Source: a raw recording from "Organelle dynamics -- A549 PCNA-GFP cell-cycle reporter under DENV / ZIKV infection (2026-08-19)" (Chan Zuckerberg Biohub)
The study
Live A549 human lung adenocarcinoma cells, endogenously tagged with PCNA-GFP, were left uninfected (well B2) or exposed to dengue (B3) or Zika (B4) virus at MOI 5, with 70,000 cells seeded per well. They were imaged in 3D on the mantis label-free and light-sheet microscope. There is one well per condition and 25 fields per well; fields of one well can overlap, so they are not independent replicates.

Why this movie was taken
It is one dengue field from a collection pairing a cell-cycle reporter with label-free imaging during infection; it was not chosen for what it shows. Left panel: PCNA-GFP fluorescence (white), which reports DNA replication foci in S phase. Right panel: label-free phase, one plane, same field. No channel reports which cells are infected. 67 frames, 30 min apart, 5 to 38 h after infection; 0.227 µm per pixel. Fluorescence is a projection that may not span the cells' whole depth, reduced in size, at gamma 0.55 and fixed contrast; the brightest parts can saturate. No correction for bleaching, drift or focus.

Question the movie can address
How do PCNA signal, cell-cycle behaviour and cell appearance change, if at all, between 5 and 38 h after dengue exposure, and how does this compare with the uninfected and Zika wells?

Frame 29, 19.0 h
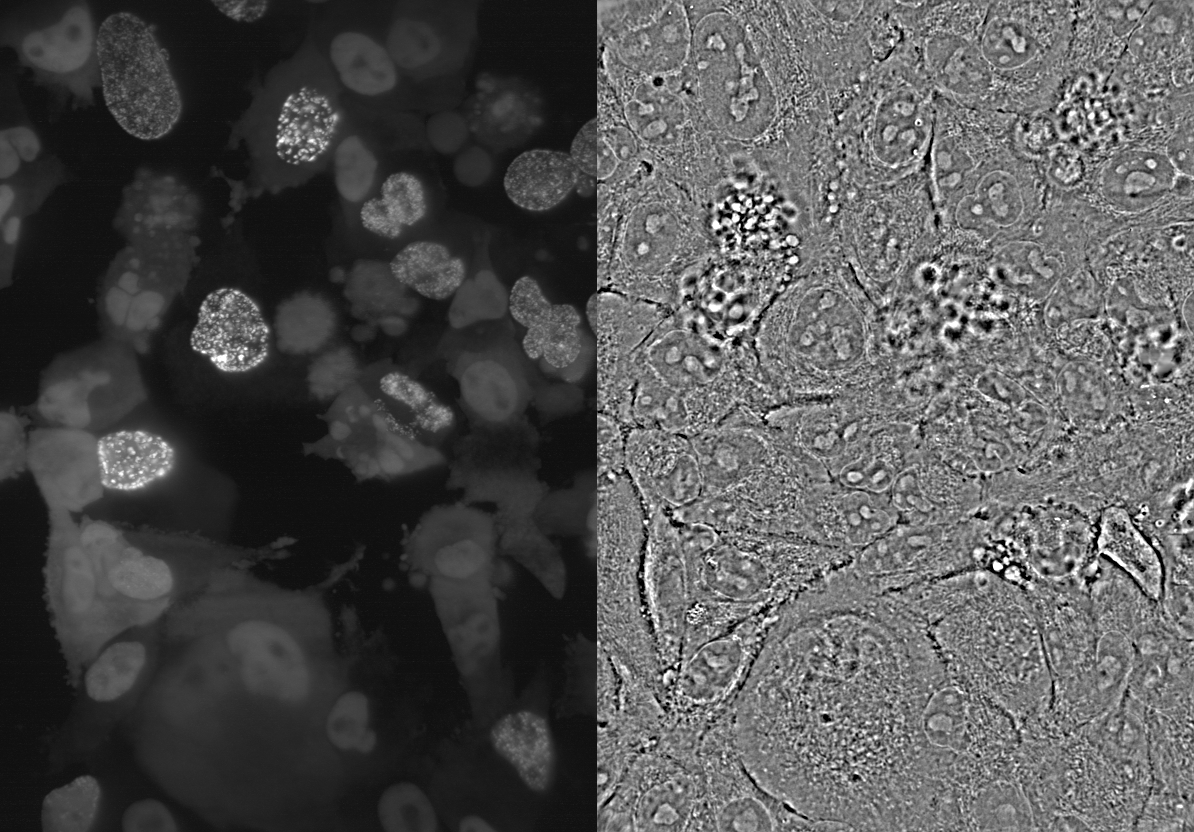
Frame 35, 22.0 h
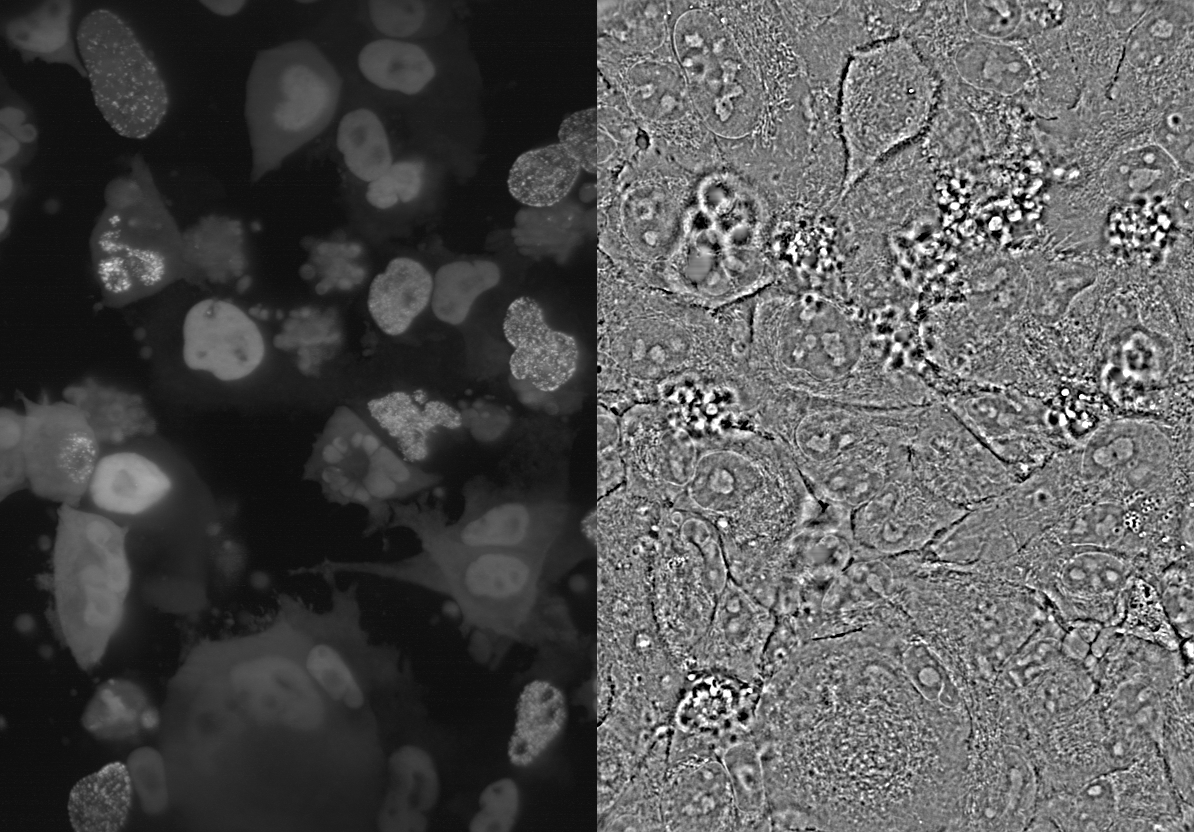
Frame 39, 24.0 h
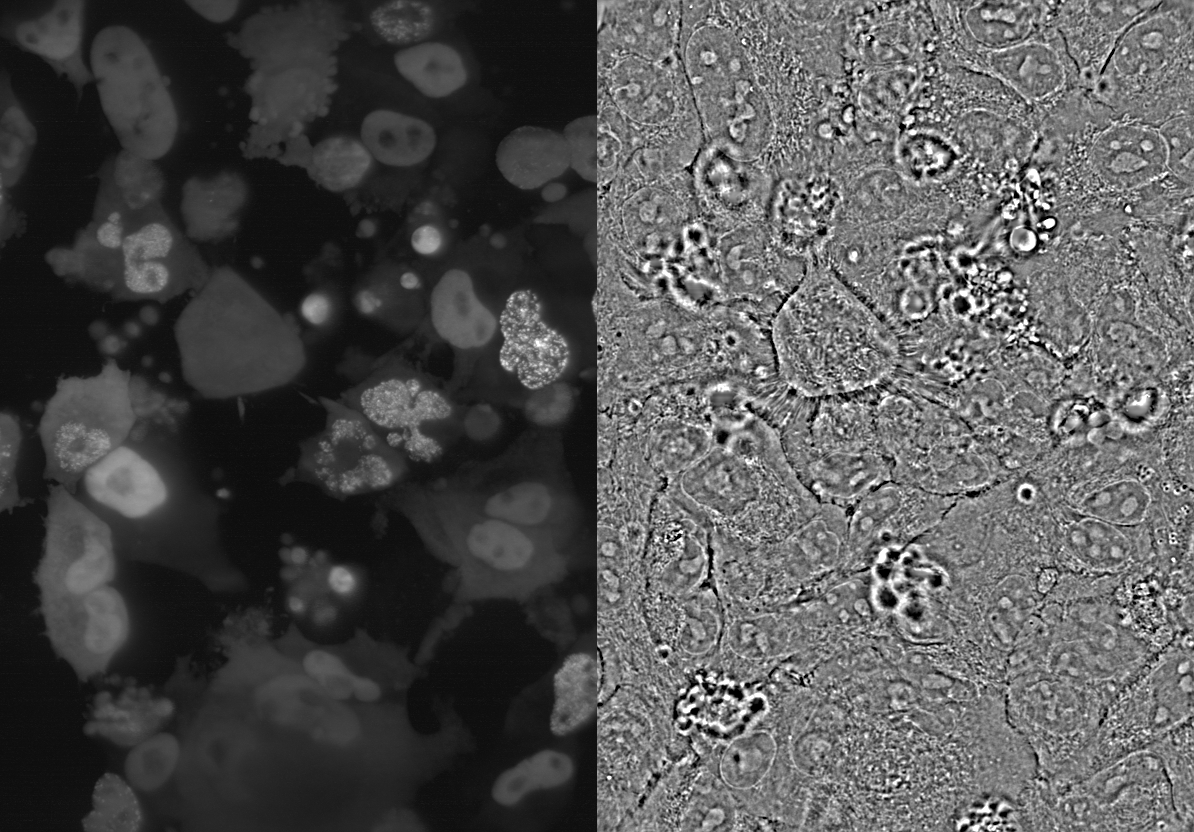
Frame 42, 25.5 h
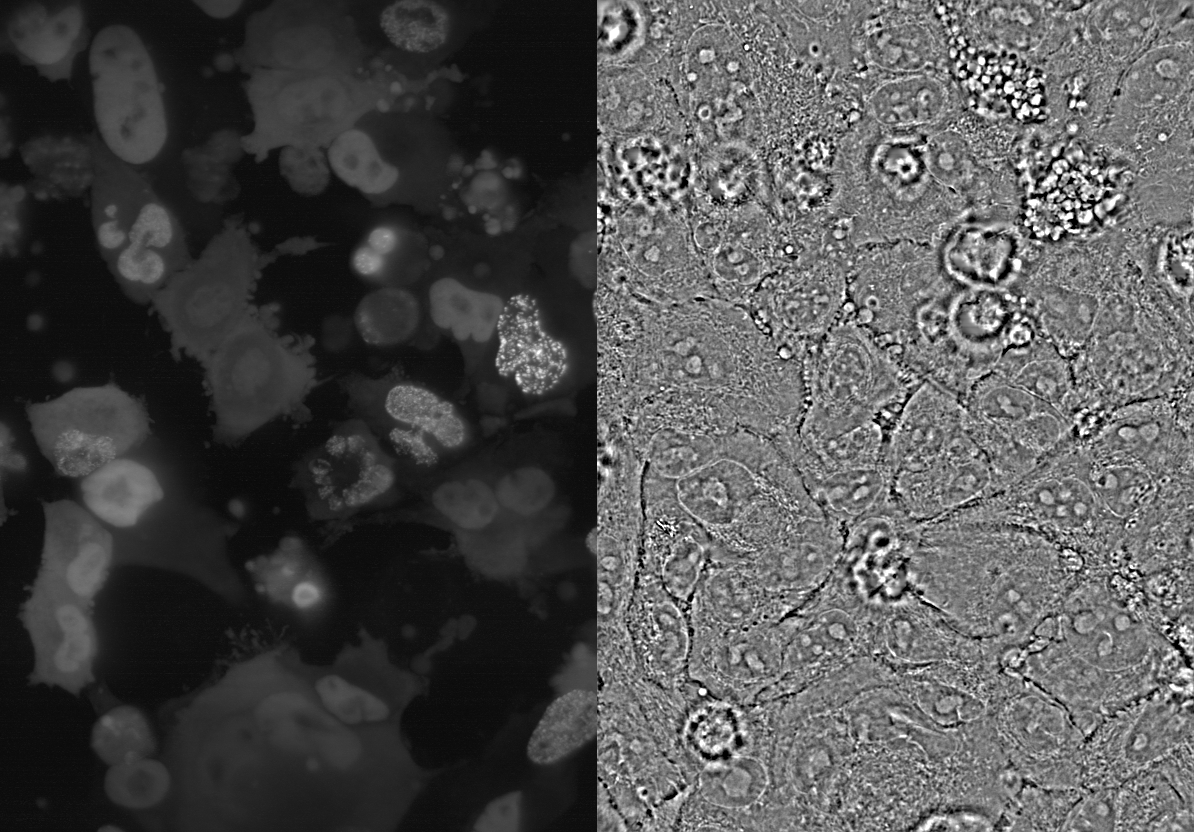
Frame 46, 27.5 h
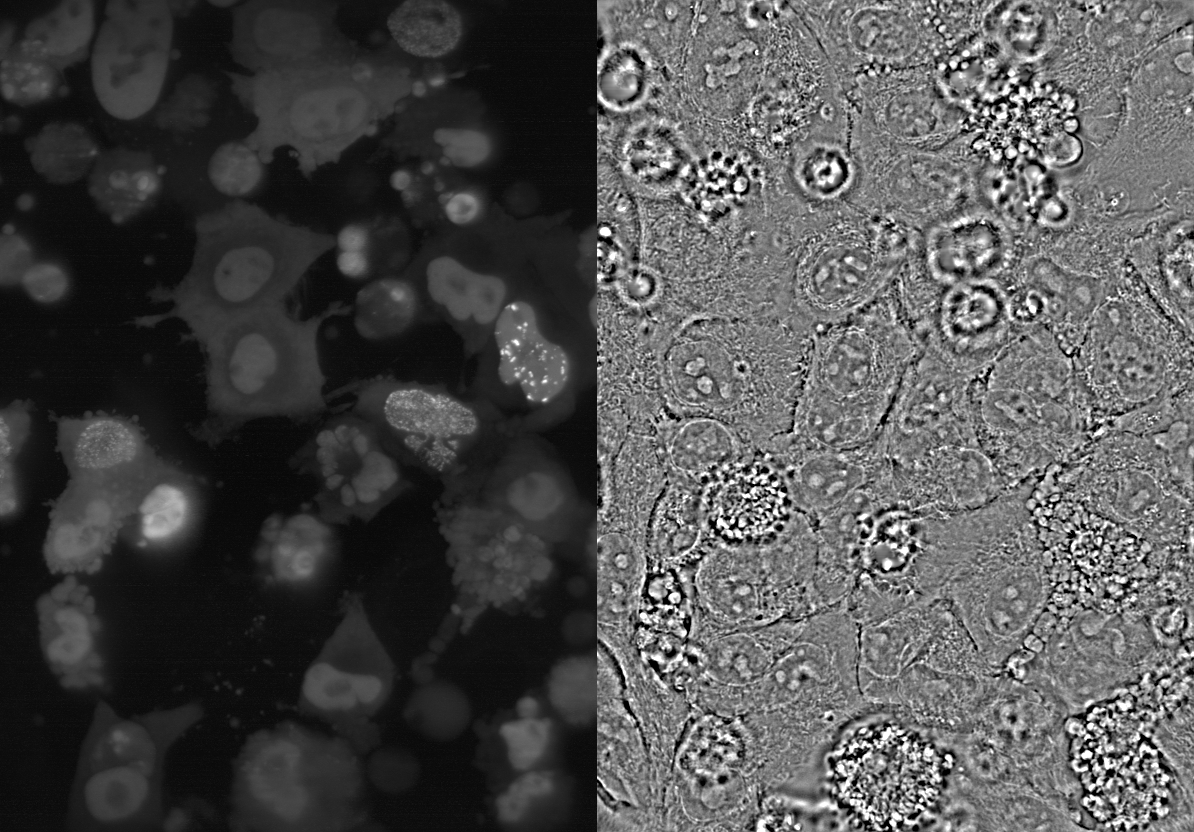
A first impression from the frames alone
PCNA focus sequence runs backwards in a multinucleate cell: brightest and coarsest at onset, then fading before death. Seen: all nuclear bodies are smooth at 21.5 h and carry intense, partly coarse foci at 22.0 h. The foci then become finer and weaker in every body together through 24–25.5 h, are lost by about 26 h, and the cell breaks up by 27 h. Known: ordinary S phase goes from fine foci to coarse clusters and then unloads, as several neighbours show over about 13 h or more. Inference: this may not be normal S phase. Abrupt PCNA loading in damaged or under-licensed nuclei, mass repair synthesis, or a synchronous burst of origin firing that exhausts itself would each fit better. A real late-S pattern hidden by bleaching or a focus change is less likely, because neighbours keep bright foci over the same interval.

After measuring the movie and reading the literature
"Backwards" replication foci are ordinary S-phase entry
A multinucleate cell in the dengue well switched on bright DNA-replication spots that then faded before it died, but 33 of 34 tracked nuclei across dengue, Zika and uninfected wells also began DNA replication with bright spots that then faded.

Tests that could not be run come first. There is no EdU, γH2AX or RPA signal and no full-depth stack, so whether DNA is being made, repaired or abandoned is untested. Focus size could not be judged: both measures failed on visibly coarse late-S nuclei. No multinucleate reference passed the onset filter, and the target had to be segmented separately.

What is seen: all bodies of a multinucleate cell are smooth to 21.5 h. At 22.0 h nuclear PCNA nearly doubles and foci appear in large and small bodies in the same half-hour. Focus contrast falls from 0.29 to 0.09 by 25.5-26 h and the cell has collapsed at 27.0 h. Thus the time course is confirmed; coarseness at onset is not.

The interpretation fails on a simple comparison. In 33 of 34 onsets followed for 5 h, from dengue, Zika and three uninfected fields, contrast jumps and then falls below 0.8 of its peak within 2.5-4.5 h. Six of six uninfected onsets do so. One dengue-well nucleus does not; a stricter selection gave 29 of 32, one of its three exceptions being a false onset. Later, long tracks climb to the late-S pattern. This cell's first hour lies inside that range. It began S phase about 12 h after a mitosis seen at 10.0 h, and died within 5 h of S entry. What looked reversed is the opening part of an ordinary S phase. That the foci are replication sites is inference from the reporter and the match.

One measurement goes against a wholly ordinary reading. The target fades further than all 34 references: trough:peak 0.30 against a lowest of 0.39, and its nuclear mean falls to 1.1x baseline where the reference median stays near 1.4x. Replication may run down before death, or the projection of several overlapping bodies under debris may deepen the fade. The projection, focus or bleaching could not create the sudden onset; edges are as sharp at the end as at onset.

A look for similar losses found seven dengue-well nuclei by eye. Three regain foci, and one other dengue-well nucleus broke up with texture still present, which speaks against a fixed order of loss before death. None was accepted in Zika or uninfected fields, but with one well per condition and selection after the fact this is only a lead.

No paper accompanies the data. The nearest opened paper, PMC3447815, describes the same diffuse-to-speckled switch at S entry; PMC5464964 describes the late maximum. PMC8035210 reports multinucleated RPE1 cells without PCNA foci; this single A549 cell differs.

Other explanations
1. Mass repair or damage loading of PCNA: for, multinucleate and dead within 5 h. Against, onset amplitude and look match S entry in uninfected nuclei. Untested directly (needs EdU, γH2AX, RPA). About 7%.
2. Abnormal origin burst that exhausts itself: for, the deeper fade and nuclear mean returning to 1.1x (reference median about 1.4x). Against, the start is normal. Under 5%. A normal start followed by run-down is a variant of the best explanation.
3. Fine early pattern missed before 22.0 h: frames 30-34 are smooth; only a phase shorter than 30 min could be missed. Some reference nuclei show faint dots one frame earlier (a check gallery). Under 5%.
4. Projection, focus or bleaching: cannot make foci appear in all bodies at once with a near-doubled nuclear mean, but could deepen the fade. Edge sharpness argues against defocus, slight cytoplasm dimming against strong bleaching. About 25% as a contributor to the tail.

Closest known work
Nearest: PMC3447815 (opened, passages): live endogenous PCNA, HeLa; homogeneous nucleus turns speckled at early S, foci enlarge in mid S. Same: diffuse-to-focal switch marks S entry. Differs: an early contrast peak followed by a trough is not in the passages I read; finer resolution there.
PMC5464964 (opened, passages): endogenous mRuby-PCNA, RPE-1; level rises at S onset, granularity peaks at the end of S. Differs: no early peak in the passages read.
PMC4448323 (opened, passages): small evenly spread foci in early S; single images.
PMC8035210 (opened): multinucleated RPE1 after CENP-E inhibition, no PCNA foci for at least 14 h after mitosis. Differs: this one A549 cell forms foci about 12 h after mitosis.
PMC11765805 (opened, passages): hydroxyurea rapidly removes PCNA from foci, with recovery on washout. Possible parallel to the mid-S losses; no virus.
PMC8024479, PMC5618009 (not opened, abstracts only): flavivirus-induced apoptosis.
Left as new: at most the two-phase contrast curve at this resolution, and an untested lead on mid-S loss of foci.

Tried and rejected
- Reversed S-phase order: rejected, 33 of 34 reference onsets fade after a peak.
- Coarseness measures: withdrawn, both fail the late-S positive control.
- 'Below the 5th percentile' from the strict selection: withdrawn as the main comparison, because that selection required contrast above 0.15 for 1.5 h after onset and so excluded fast faders. With the rule relaxed the target is still the lowest.
- Same-pipeline measurement of the target: failed, mask includes cytoplasm.
- Mid-S loss candidates rejected on viewing: two in dengue 0085, three in Zika, main (574,532) at the edge, main (535,172) possibly a real late exit.
- Of 14 focal track ends viewed in the two dengue movies, most were tracking breaks.
- No test of dengue against controls: one well, dependent fields, post hoc selection.

